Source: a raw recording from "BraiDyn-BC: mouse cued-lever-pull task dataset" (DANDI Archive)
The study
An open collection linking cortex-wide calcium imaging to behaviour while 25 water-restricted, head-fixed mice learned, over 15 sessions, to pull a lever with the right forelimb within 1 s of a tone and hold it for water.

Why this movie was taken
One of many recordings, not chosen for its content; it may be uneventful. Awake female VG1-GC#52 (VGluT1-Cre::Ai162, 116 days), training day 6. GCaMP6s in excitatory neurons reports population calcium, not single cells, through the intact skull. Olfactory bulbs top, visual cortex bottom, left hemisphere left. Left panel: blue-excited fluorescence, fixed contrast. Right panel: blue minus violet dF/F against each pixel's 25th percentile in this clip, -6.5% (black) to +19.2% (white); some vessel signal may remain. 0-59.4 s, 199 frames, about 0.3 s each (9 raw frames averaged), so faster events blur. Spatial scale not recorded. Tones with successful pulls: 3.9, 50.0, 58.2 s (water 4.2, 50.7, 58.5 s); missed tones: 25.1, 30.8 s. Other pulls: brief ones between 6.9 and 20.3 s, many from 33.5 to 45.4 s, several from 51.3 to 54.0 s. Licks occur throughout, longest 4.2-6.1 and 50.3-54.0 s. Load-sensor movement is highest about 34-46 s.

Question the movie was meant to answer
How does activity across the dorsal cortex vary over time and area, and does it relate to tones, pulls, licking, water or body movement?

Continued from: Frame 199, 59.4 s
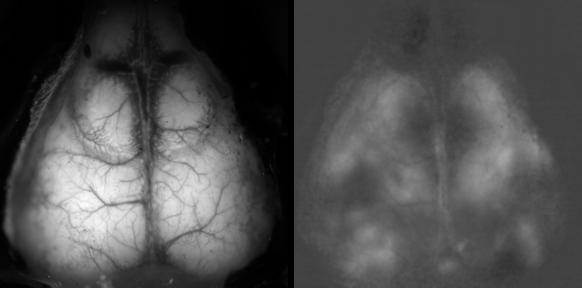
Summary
Excitatory neurons across the dorsal cortex shift between networks, and GCaMP6s reports their pooled, slowed activity. Three patterns recur. With licking, anterolateral motor and lateral mouth or face cortex activate on both sides, strongly in the two long drinks (4.8-5.7, 51.3-51.9 s) and more weakly with short, unrewarded licks (2.4, 10.2, 13.8, 28.2, 42.9, 57.0 s). With body movement, limb somatosensory, posterolateral and retrosplenial cortex activate on both sides, briefly in most bouts but continuously from about 33.3 to 46.8 s, probably through sensory feedback plus arousal. In lulls, limb and lateral somatosensory cortex fall below reference while visual patches fire, often unequally between hemispheres (1.2, 9.3, 16.5, 23.4, 27.0-27.6, 30.3-30.9, 48.6 s). The cortex usually leaves these lulls as licking starts. The deepest lull is at 0.6 s; another widespread one, at 55.8 s, follows drinking. Vessel signals flare with pulls and licks, so motion and blood inflate some broad rises.

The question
The movie answers this largely, by association. Areas divide by behaviour: anterolateral motor cortex follows recent licking (correlation about 0.8) and hardly follows body movement, while limb, posterolateral and retrosplenial cortex follow body movement (about 0.8) and only weakly licking. Licks without a pull still raise frontal cortex (2.4, 28.2, 57.0 s), so neither pulling nor water is needed, though the response is larger in the long drinks. Pulls add little that body movement does not explain, and limb activity can start before the pull (3.9 s) and outlast it (46.8 s). Tones relate weakly: licking was already under way before the one at 25.1 s and followed the missed one at 30.8 s. Only the 50.0 s tone preceded a clear switch out of a lull that led to a reward, mixed with licking and pulling. Three rewarded and two missed trials, averaged to 0.3 s, cannot establish cause.

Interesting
1. Every episode of right visual activity over a limb-cortex trough (about nine) overlapped or was followed by licking within about 1.5 s, against about half expected when lick times are shifted. A quiet, alert pause may precede self-started licking. Fairly sure here, less so in general: two other day-6 mice show it at a looser threshold, and a day-14 mouse does not. Record pupil, eye and face video, and repeat in darkness.

2. The olfactory bulbs are low before many lick bouts, lower still during long drinks (5.7, 52.5 s), and bright soon after (6.9, 54.3 s). The pattern is fairly sure in this mouse, but bulbs rise during licking in two of three other mice, so drinking does not generally suppress them. The rise after licking is commoner. Sniffing is a guess; record respiration.

3. During prolonged pulling, limb cortex stays active on nearly equal sides while anterolateral motor cortex is low except around licks (34.5, 40.8, 42.9 s). Whole-body feedback may dominate over right-forelimb signals. The pattern is fairly sure, the cause unsure. Track all limbs, regress out movement and blood signals, and compare left-forelimb pulls.

